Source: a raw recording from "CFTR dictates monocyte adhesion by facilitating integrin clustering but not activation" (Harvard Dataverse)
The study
The authors ask how CFTR, the channel mutated in cystic fibrosis, affects monocyte adhesion and the integrins that mediate it. The flow-chamber recordings cover three experiment days, with or without the chemokine CCL2 and with 0, 10 or 50 µM CFTR inhibitor.

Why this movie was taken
It is one of several fields from 14 September 2022 without CFTR inhibitor and without CCL2 (the latter inferred from the folder label NA, 'Vehicle' in the sheets). 'Adherence' names the assay, not what each cell does. The cell source is not recorded for this assay; other folders use human blood monocytes. The sheets say '5P10I'; the paper describes a coating of P-selectin and ICAM-1. Shear stress and time since perfusion began are unknown. Greyscale is transmitted light with DIC-like relief; nothing is fluorescently labelled, so integrins cannot be seen. Dark bands at top and bottom appear to be channel walls. 512 x 512 px, about 0.97 µm per pixel (inferred); 30 raw frames, 0.1 s apart (inferred), 0 to 2.9 s, no registration or shading correction. Cell density differs between fields.

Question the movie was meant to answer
Over about 3 s under flow, which monocytes stay in place and which move, without inhibitor or chemokine?

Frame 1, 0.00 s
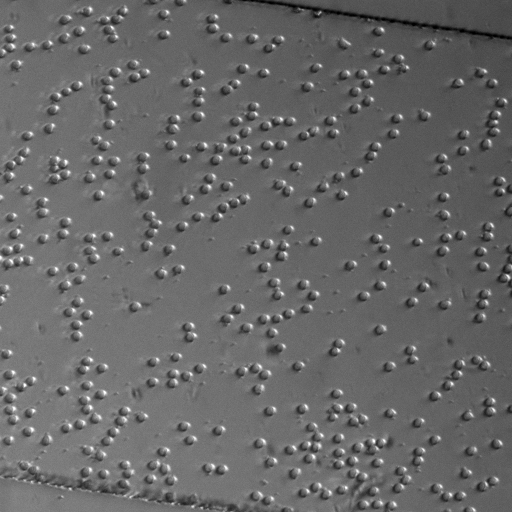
Monocytes, or cells used as such (the source is not recorded), lie between the walls of a flow chamber whose floor stands in for inflamed endothelium, carrying P-selectin and ICAM-1. In vessels, PSGL-1 on the monocyte forms fast, short-lived bonds with P-selectin, so the cell is caught and rolls as bonds form ahead and break behind. β2 integrins such as LFA-1 then bind ICAM-1. They hold firmly once switched to a high-affinity state, classically by chemokine signalling, though PSGL-1 engagement alone can partly activate them. With neither CCL2 nor CFTR inhibitor here, the recording probes this baseline: which cells hold against flow and which move.

Several hundred cells are already at the floor, in one focal plane. Nearly all are compact and round, roughly 9–10 µm across, without obvious spreading or a leading edge, so they probably sit at an early, selectin- or integrin-tethered stage rather than crawling. Many form short strings and small clusters. In other leukocytes, bound cells capture passing ones through L-selectin and PSGL-1, which could explain this, but so could local flow disturbance or patchy coating. A single frame cannot separate rolling, arrested and merely settled cells; displacement over the next three seconds can.

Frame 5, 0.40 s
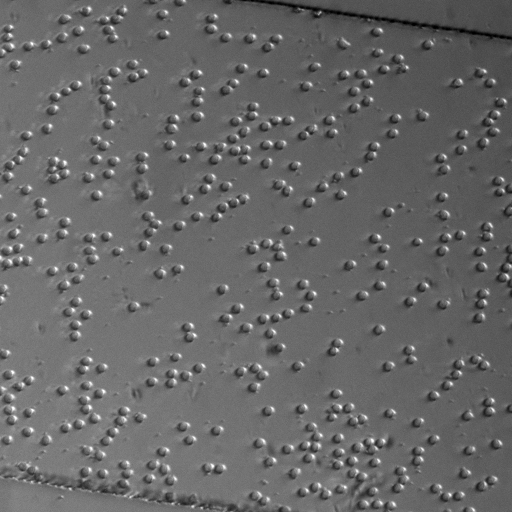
Most of these cells are held loosely rather than arrested: under flow they creep along the channel, all the same way, typically by about 0.5–2 µm in 0.4 s, or a few µm/s. Fixed debris and the walls do not shift, so this is cell movement. A minority barely move, and a few travel about 3–5 µm. Neighbours within one string separate, so local flow alone is unlikely to set the pace; each cell's own bonds probably do.

Two cells near mid-chamber show different modes. One slides steadily at about 12 µm/s. Another nearly holds for 0.3 s, then jumps about 5 µm within a single 0.1 s interval, as expected if its rear tethers fail and new ones catch it. Slow, uneven motion fits P-selectin–PSGL-1 rolling, and makes merely settled, unbound cells less likely, though shear is unknown. The near-stationary cells may have engaged ICAM-1 through β2 integrin, or may just be pausing between bond failures.

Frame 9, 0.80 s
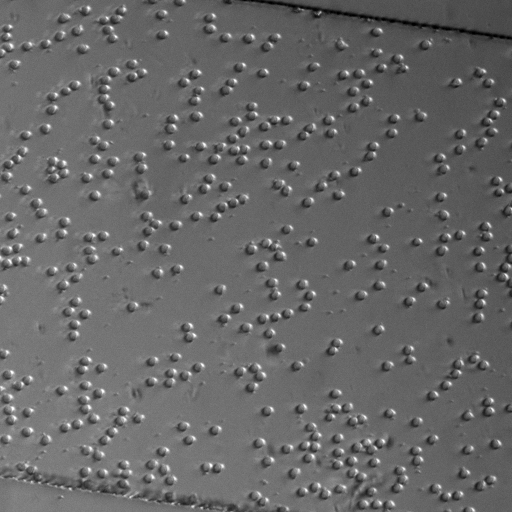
The monocytes are still mostly tethered rather than arrested, and speed varies from cell to cell even between touching neighbours. Most creep the same way as before, about 0.5–2 µm in this 0.4 s. In one pair, a cell slides about 4 µm while its partner scarcely moves, so the gap between them changes. Two others cover 3–4 µm, advancing over successive 0.1 s steps rather than in one jump. That is what many short-lived bonds, probably P-selectin–PSGL-1, would give when they break and reform often enough to average out.

Some cells move less. A compact group of about five keeps its arrangement, but it too slips downstream, by about 0.3–0.6 µm against roughly 0.8 µm for a typical cell. More selectin bonds or some integrin–ICAM-1 attachment could slow it. Contact alone does not explain this, since other touching cells move as fast as isolated ones.

The tethered cells stay round, and none clearly detaches within the field. By 0.80 s, though, a blurred cell has appeared among bound cells near the lower wall, where there was none 0.1 s earlier. No bound cell upstream is missing, so it has probably come from the stream and is only beginning to be slowed.

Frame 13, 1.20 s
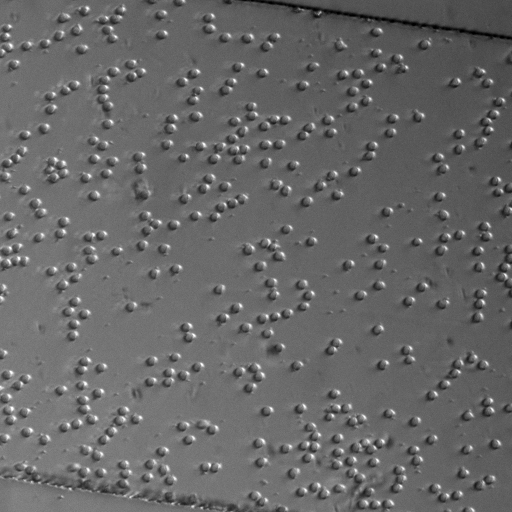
The cells keep creeping downstream on bonds that turn over, while cells from the stream are being slowed at the floor. The newcomer near the lower wall edges along at about 4 µm per 0.1 s until it meets the next bound cell, at 1.00 s. Its hold then fails: within 0.1 s it leaps about 30 µm past two bound cells, but it slows again to 3–4 µm in the next 0.1 s. It has therefore not simply been swept away. Brief contacts with the floor or with bound cells can brake a passing cell, lose it and brake it again.

Between 1.10 and 1.20 s a second cell appears just downstream of an already tethered one. Its drawn-out, softer outline shows that it is not yet settled. In other leukocytes, a bound cell can slow or catch a passing one through L-selectin and PSGL-1, and this could be such a contact. Floor P-selectin would serve as well.

Most tethered cells again advance about 0.5–1 µm, while a few cover 3–6 µm, including an isolated cell in the lower half of the channel that moves about 5 µm. The compact group of five moves only 0.4–0.5 µm. It is slower than most but still slipping, which fits more bonds or some integrin engagement without distinguishing the two.

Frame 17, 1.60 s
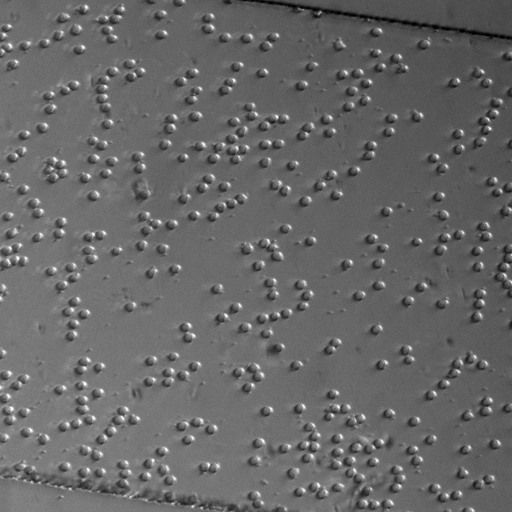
The cell that appeared beside a bound one by 1.20 s has been caught. It moves about 5–6 µm downstream in this 0.4 s, mostly early, then creeps like its neighbours as its outline sharpens. At 1.30–1.50 s a thin strand spans the widening gap back to the bound cell, and it is no longer seen joining them at 1.60 s. It is probably a membrane tether drawn out between the two, so contact with the bound cell may have shared the braking with P-selectin–PSGL-1 bonds to the floor. Slowing does not show that the cell has arrested, nor that integrins are engaged. The newcomer near the lower wall also slows, covering about 8 µm and little of it at the end.

Other attachments fail. Within the dense group toward the lower wall, a cell that had crept sharply in focus since 0.00 s lets go between 1.50 and 1.60 s. It blurs and slips about 5 µm across its downstream neighbour. Another fast cell nearby covers about 7 µm, including a 3 µm jump in the last 0.1 s, fitting a tether failure followed by recapture. One string at the downstream edge loses a cell between 1.20 and 1.30 s, which detached or slipped out of view. The compact group of five keeps together but creeps 0.5–1 µm, now about the typical pace.

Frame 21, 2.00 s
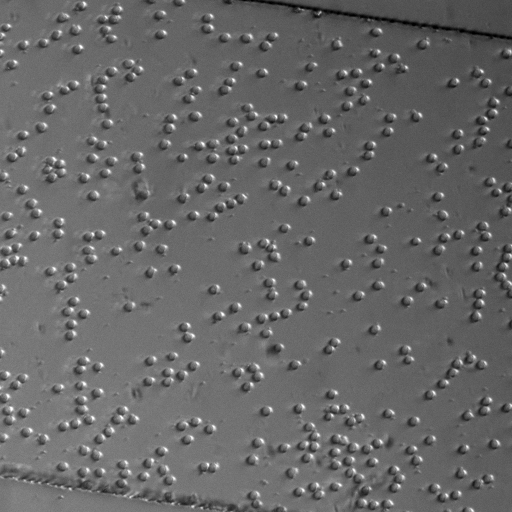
Attachments fail here with two outcomes, recapture and loss. The cell that let go within the dense group toward the lower wall slides past its neighbour by roughly 9 µm in the first 0.1 s. It then covers only about 10 µm more in shorter steps and ends against the next bound cell downstream, its outline sharper. The sharpening suggests that it has settled to the floor plane as well as slowed. Floor P-selectin could be braking it through PSGL-1, and so could cell–cell L-selectin–PSGL-1 bonds. The downstream neighbour may also simply block its path, so this is slowing, not proven arrest.

At the lower wall, near the downstream edge, two or three touching cells are lost together. They had crept slowly until about 1.70 s, then quicken to 1–2 µm per 0.1 s. At 2.00 s only a smear lies along the wall where they had been. Once one gave way it may have loaded or dragged its neighbours, though a shared weak attachment would look alike.

Elsewhere rolling stays uneven. One mid-chamber cell that had moved barely 2 µm in 1.6 s jumps about 4 µm in 0.1 s and ends 6–7 µm further on, so slow creep does not mark a lasting hold. The compact group of five creeps about 0.7–1.3 µm, making 3–4 µm since 0.00 s.

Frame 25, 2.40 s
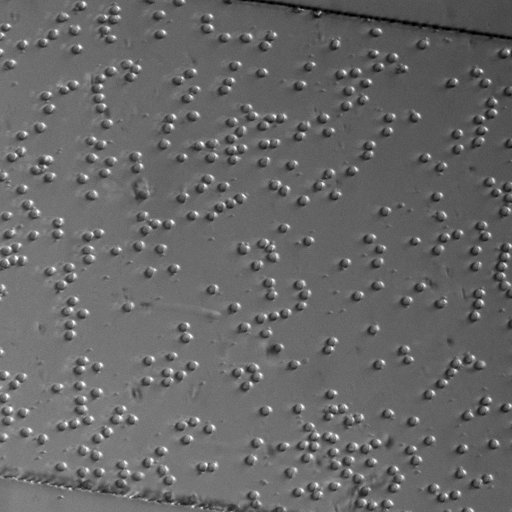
The attachments go on giving way, and a mid-chamber cell breaks free altogether. It had been creeping and is still bound at 2.30 s but missing at 2.40 s, where a pale streak runs about 70 µm downstream from its former position. That is probably the cell itself, released and swept along during the exposure, so its last tethers failed together faster than new ones formed. At hundreds of µm/s or more, against a few for its neighbours, it shows how much the bonds brake the others.

The compact group of five also yields, between 2.10 and 2.20 s. Its upstream cells smear and slide downstream onto their partners, while the lowest cell moves only about 2 µm. The displaced cells then slow and stay crowded together, recaptured by floor bonds or checked by cell contact. The group had already crept 3–4 µm since 0.00 s, close to the field's typical pace, so this is a sudden slip by rolling cells rather than the loss of a firm arrest.

In the dense group toward the lower wall, the cell that had stopped against a bound neighbour overlaps it at about 2.20 s and lies just downstream of it by 2.40 s. It has apparently passed over it, so the neighbour delayed it without holding it. Most other cells still creep.

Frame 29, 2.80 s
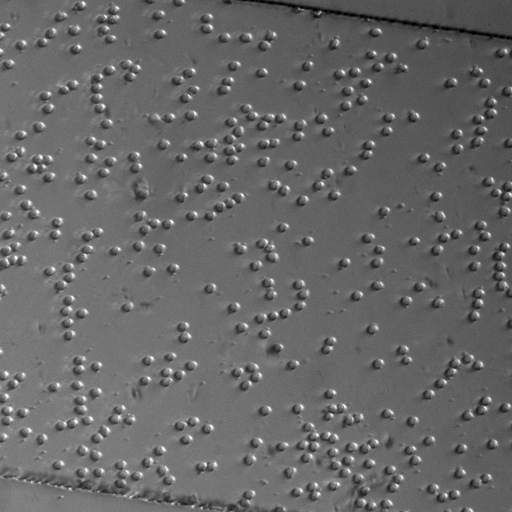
The tethers keep failing cell by cell, and most of these failures end in renewed holding rather than loss. The cells that had piled together in the group of five separate into a tight side-by-side cluster between 2.50 and 2.70 s. They then creep at about the usual pace, roughly 1–3 µm in 0.3–0.4 s, so they are tethered again but not arrested. That fits recapture by floor bonds, perhaps helped by contact. In one pair, a cell jumps about 4–5 µm between 2.60 and 2.70 s, then resumes creeping while its partner scarcely moves.

A larger slip comes after 2.70 s. In a pair toward the upper wall, one cell disappears from its place and a blurred cell lies about 15 µm away, downstream and to the side of its partner. It is probably the same cell swinging past its neighbour, although a release plus a new arrival would look alike. Its blur suggests it is not yet settled.

The streak is gone and the released cell's site stays empty, supporting true detachment. Most cells still creep 0.5–1.5 µm, so without CCL2 or inhibitor the baseline looks like slow, slipping tethering, with lasting arrest unproven.

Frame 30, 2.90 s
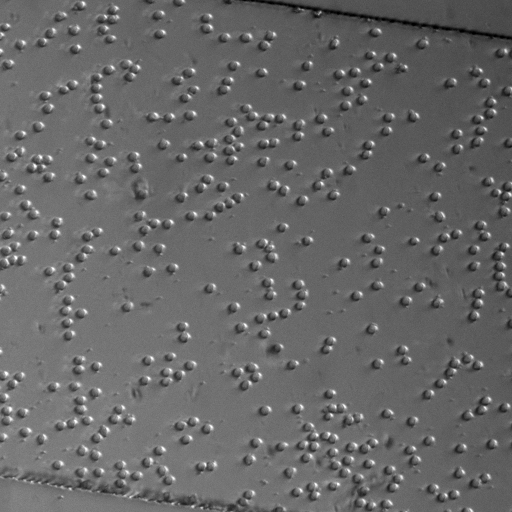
The slipped cell in the pair toward the upper wall has been caught again. After its roughly 15 µm displacement, it moves only about 1–2 µm in this 0.1 s, its outline sharpens, and its partner scarcely moves. A thin strand spans the gap between the two cells. The partner already carried a short projection on this side before the slip, so the strand may be that projection drawn out, probably as a membrane tether of the kind rolling leukocytes form. It would help explain how the slipping cell swung past and was braked. A projection merely lying against the other cell could look similar, and floor bonds probably share the load. The strand makes a swing past the partner likelier than a release plus a new arrival.

Elsewhere, one cell toward the lower wall steps about 2 µm, while most move less than half a micron. Over the whole recording, nearly all cells slip slowly, only about one in twenty-five stays within 2 µm, and few clearly detach. Three seconds without CCL2 or inhibitor therefore shows braking, but cannot identify integrin-dependent arrest.

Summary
In vessels, monocytes resist flow through fast P-selectin–PSGL-1 bonds and firmer β2 integrin–ICAM-1 bonds. Here, cells presumed to be monocytes are already at the coated floor at 0.00 s, round and unspread. Most then creep downstream at roughly 1–3 µm/s, and touching neighbours match each other's pace no better than random pairs. Bond turnover probably sets this pace, and occasional jumps of about 4–5 µm suggest that a tether fails and another catches.

New cells gain hold. One appears near the lower wall at 0.80 s, leaps about 30 µm at 1.00–1.10 s and slows again by 1.60 s. Another reaches the floor beside a bound cell by 1.20 s and is caught by 1.60 s. Bound cells also fail. One in the dense group lets go by 1.60 s, slows by 2.00 s and passes its neighbour by 2.40 s. Two or three cells at the lower wall are swept off at 2.00 s. A compact group of five, creeping until then, slips at 2.10–2.20 s and re-forms by about 2.70 s. A mid-chamber cell probably detaches by 2.40 s, leaving a streak of about 70 µm. A cell toward the upper wall slips about 15 µm after 2.70 s and is caught by 2.90 s.

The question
The movie partly answers it. Of about 330 cells followed from 0.00 to 2.90 s, about two thirds move 3–8 µm (median about 6 µm) and about a quarter move further, six of them beyond 14 µm. Only about 4% stay within 2 µm. A cell's pace in one 0.4 s interval partly predicts the next but hardly predicts it 2 s later, so most slow cells are pausing rather than belonging to a fixed arrested class. "Staying" still depends on the threshold and duration chosen. Three seconds cannot separate arrest from slow rolling or a pause, and the molecules holding each cell are unseen. Two other uninhibited fields of the same day have medians of about 7 and 10 µm, and one field with 50 µM inhibitor about 6 µm. So few fields say nothing firm about CFTR, and none here tests CCL2.

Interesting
1. Cells touch more often than random placement would give (about 51% against 40% have a neighbour within 13 µm), and touching pairs lie across the flow more often than along it. Bound cells may help catch others through L-selectin–PSGL-1, but a cell caught that way should tend to lie downstream, so collisions or patchy coating may contribute. The arrangement is measured; the cause is uncertain. Test by following arrivals with and without L-selectin blockade.

2. A thin strand joins a newly caught cell to its bound neighbour at 1.30–1.50 s, and another joins the slipped cell to its partner at 2.90 s. In neutrophils on P-selectin, tethers 2–30 µm long carry load, and the cell jumps forward when one breaks [PMC4928115]. Confidence is moderate, since one partner already bore a short projection. Test with a membrane dye and faster, higher-magnification imaging.

3. Creep is very slow, while the streak implies that a released cell travels at hundreds of µm/s. In neutrophils, P-selectin engagement can activate nearby β2 integrin within a second, without chemokine, and β2 integrin supports slow rolling [PMC9692129]. That might add to selectin bonds here, but many selectin bonds or low shear could suffice. The slow creep is clear; integrin involvement is a guess. Test with P-selectin alone, LFA-1 blockade and calibrated shear.

